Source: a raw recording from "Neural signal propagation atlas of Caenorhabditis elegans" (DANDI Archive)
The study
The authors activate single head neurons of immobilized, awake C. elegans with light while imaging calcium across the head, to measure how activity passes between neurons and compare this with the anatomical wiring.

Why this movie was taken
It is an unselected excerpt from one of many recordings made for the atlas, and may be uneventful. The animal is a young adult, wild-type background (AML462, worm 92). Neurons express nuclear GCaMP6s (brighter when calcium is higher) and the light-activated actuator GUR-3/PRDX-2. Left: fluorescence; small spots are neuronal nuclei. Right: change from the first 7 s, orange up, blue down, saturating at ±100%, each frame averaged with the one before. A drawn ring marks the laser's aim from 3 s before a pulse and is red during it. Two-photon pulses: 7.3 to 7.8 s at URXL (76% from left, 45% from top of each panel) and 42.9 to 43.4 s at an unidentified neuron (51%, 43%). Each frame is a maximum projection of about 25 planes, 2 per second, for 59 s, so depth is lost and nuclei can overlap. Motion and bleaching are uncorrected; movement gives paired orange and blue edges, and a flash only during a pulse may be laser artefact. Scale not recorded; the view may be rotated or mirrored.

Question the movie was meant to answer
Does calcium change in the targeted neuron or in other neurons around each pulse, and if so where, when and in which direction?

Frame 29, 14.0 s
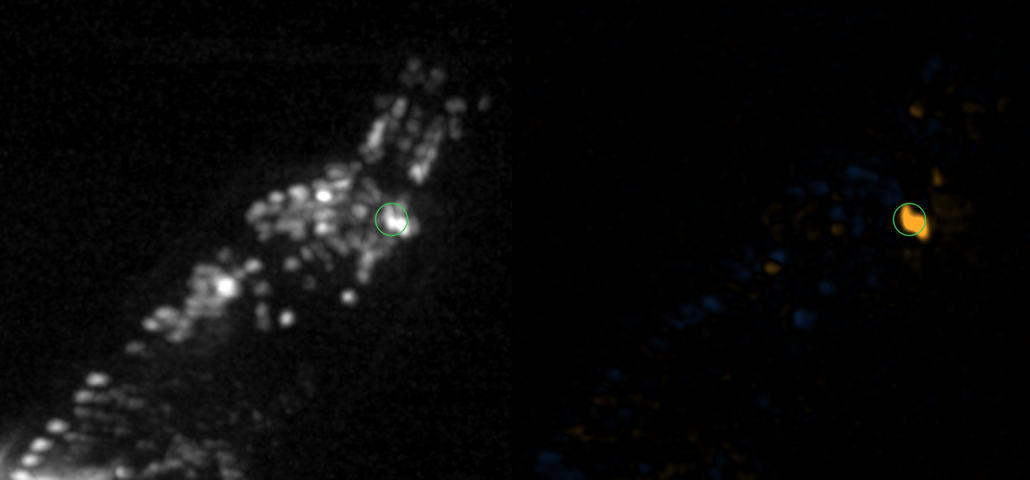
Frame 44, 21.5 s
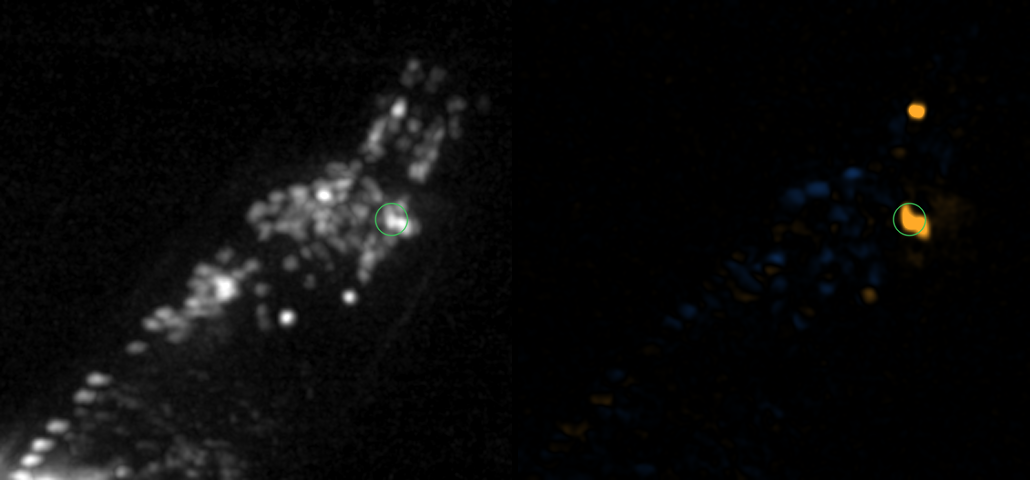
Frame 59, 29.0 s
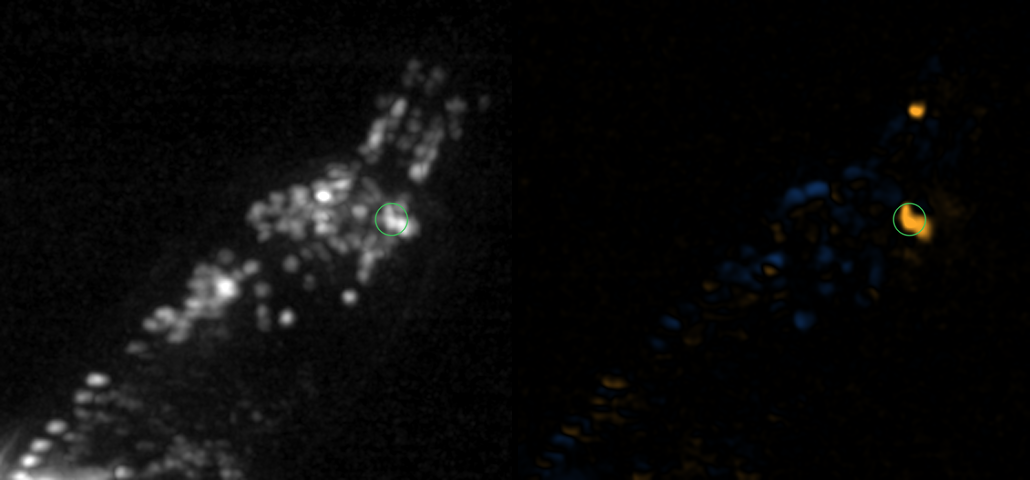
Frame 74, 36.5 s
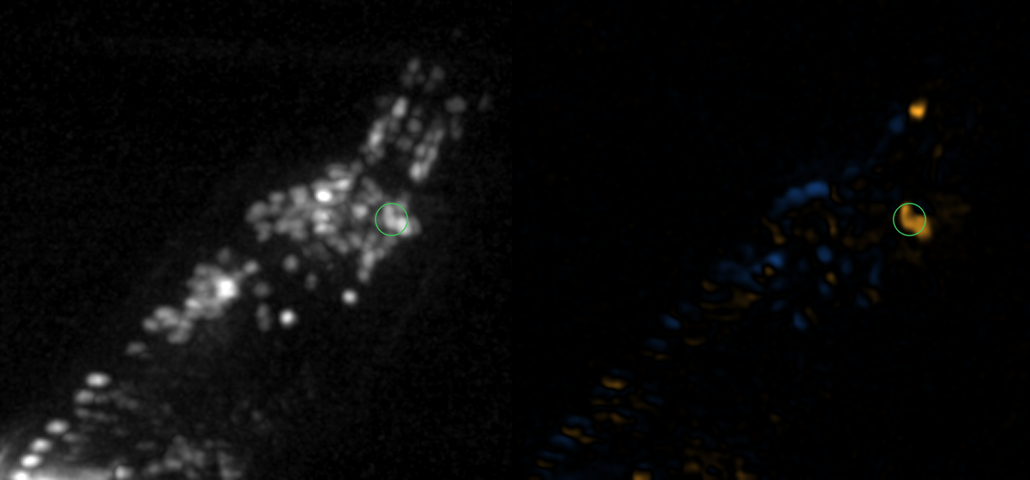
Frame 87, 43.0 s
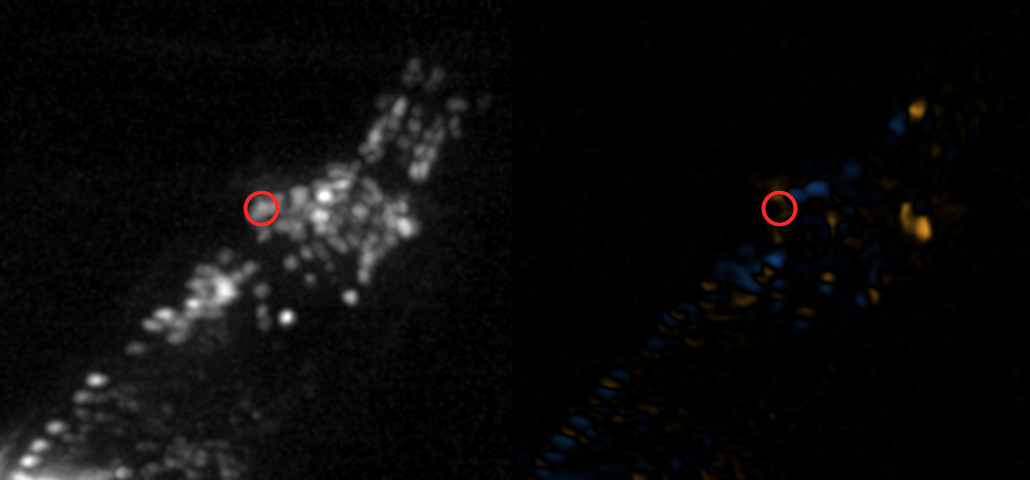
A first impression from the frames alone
One anterior neuron makes a large, slow calcium rise after the URXL pulse while its neighbours stay near baseline. The frames show a modest gain from about 12.5 s, saturation of the change map by about 18 s, a peak of about three times baseline near 23 s, and a slow decline that lags URXL's. There is no paired loss, so movement is a poor explanation. It does not rise again after the second pulse, which argues against a general arousal or imaging-light response. URX is linked by gap junction to the RMG hub, which also contacts IL2 neurons in the anterior ganglion, so an indirect electrical route is possible, but the cell is unidentified and that route is a guess. A lag of several seconds behind URXL, with so few other responders, could also reflect peptide signalling or a coincidental spontaneous event.

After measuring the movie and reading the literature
A nose-side neuron brightens after URXL is stimulated
In one trial, one unidentified neuron nearer the nose brightened strongly a few seconds after the worm's oxygen-sensing neuron URXL was hit with a laser pulse; whether the pulse caused it was not tested.

What cannot be tested here comes first: the cell is unidentified, URXL is pulsed once, none of the other five movies stimulates URX, and no mutants are offered. Cause and mechanism are untested.

What is seen is real, in one trial of one. After the pulse at 7.3 s, URXL rose slowly, half-peak at 12.5 s. One nucleus in the anterior group, 106 px away, crossed three baseline sd at 12.5 s, reached half-peak at 16.0 s, peaked at 21 s and half-decayed by 38 s. Peak dF/F is 3.1 with a tight region and 2.1 with a broader one. Of 95 nuclear peaks, it is the only sustained riser of at least 1.0 away from the targets. A nucleus touching URXL also rose, to 1.5, which the finding missed; the stimulus may not have been confined to URXL.

Could the processing produce it? Maximum projection overlaps this nucleus with a steady one, so its amplitude is uncertain. The increase nevertheless has its own centre, and the profile returns to its earlier shape. Saturation, repeated frames and drift do not explain it. Averaging affects only the change map, not the fluorescence measured here. The 59 s excerpt matters more: it gives seven seconds of baseline and hides how often this cell is active.

Did the pulse cause it? Order and timing suggest so. Among comparable non-target rises in five movies, 4 of 5 begin within 8 s after a pulse, but 1 of 5, the larger one in rec_16073038, has no recorded recent pulse. The sample is tiny, post hoc, and excludes the motion-affected rec_16073264. A smoothed URXL trace fits the anterior cell well, but it fits the same trace displaced by several seconds equally well, so I discard that test. Continued decline through the second pulse is weak evidence of specificity because the cell was still elevated.

I judge an indirect response most likely (50%), then coincidence (28%), direct or neighbour-driven excitation (20%) and artefact (2%). These are judgements. The lag, 3-5 s behind URXL, does not favour peptides: the paper reports similar timescales for unc-31-dependent and all connections. URX-RMG coupling is established, and URX is predicted to be a long-range peptide node; neither route was tested here.

The source paper already describes indirect, variable responses and warns about single events. What remains is one unconfirmed example, possibly already in its matrix.

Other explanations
(a) Coincident spontaneous event, about 28%. For: 1 of 5 comparable events had no recent recorded pulse and was larger (dF/F 3.60, rec_16073038); the case was picked because it was striking. Against: one such event in about 200 s of time outside pulse windows over 5 movies implies roughly 4% for an 8 s window, before allowing for selection; a rate from one event is very uncertain.
(b) Direct excitation of this cell's process, or drive from another cell hit together with URXL, about 20%. For: the nucleus touching URXL rose to 1.54 and stayed at 1.2 after the second pulse, independently of URXL's decay; anterior neurons send processes to the nerve ring (established knowledge). Against: the paper says most close neighbours of targets do not respond; the anterior cell starts later than URXL. Nuclear GCaMP shows no processes.
(c) Motion, focus, overlap or display, about 2%. For: overlap with a steady nucleus in the projection. Against: the increase has its own centre and shape, without paired loss, saturation or shift.

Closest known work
Nearest: PMC10632145 (opened, passages): same dataset and method; 1,310 of 23,433 pairs functionally connected, mean 2.1 hops, variable responses. Left as new: at most this single-trial URXL to unidentified-cell example, which may already be in its matrix.
PMC4440410 (opened, passages): URX drives RMG, with gap junctions and reciprocal synapses between them; differs in using oxygen stimuli and in target.
PMC5886693 (opened, passages): BAG and its peptide FLP-17 modulate URX; the opposite direction.
PMC7615469 (opened, passages): predicted peptide network in which URX is a high-degree node at long range; compatible with a peptide route, but does not test this response.

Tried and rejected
Filter fit from URXL (R2 0.91; adjacent nucleus 0.52): rejected as evidence, since time-displaced traces fit as well. Phase-correlation registration: replaced by masked cross-correlation, whose planted shift was recovered within 1 px. One script failed on an unsupported argument. The first event scan mixed in motion edges; replaced by a per-nucleus scan, which itself splits one nucleus into two peaks at URXL and merges or misses crowded cells, including the responder touching URXL. Identity by position: not attempted. Eight literature searches returned no URX-evoked response in an anterior neuron other than the source dataset as a possibility.

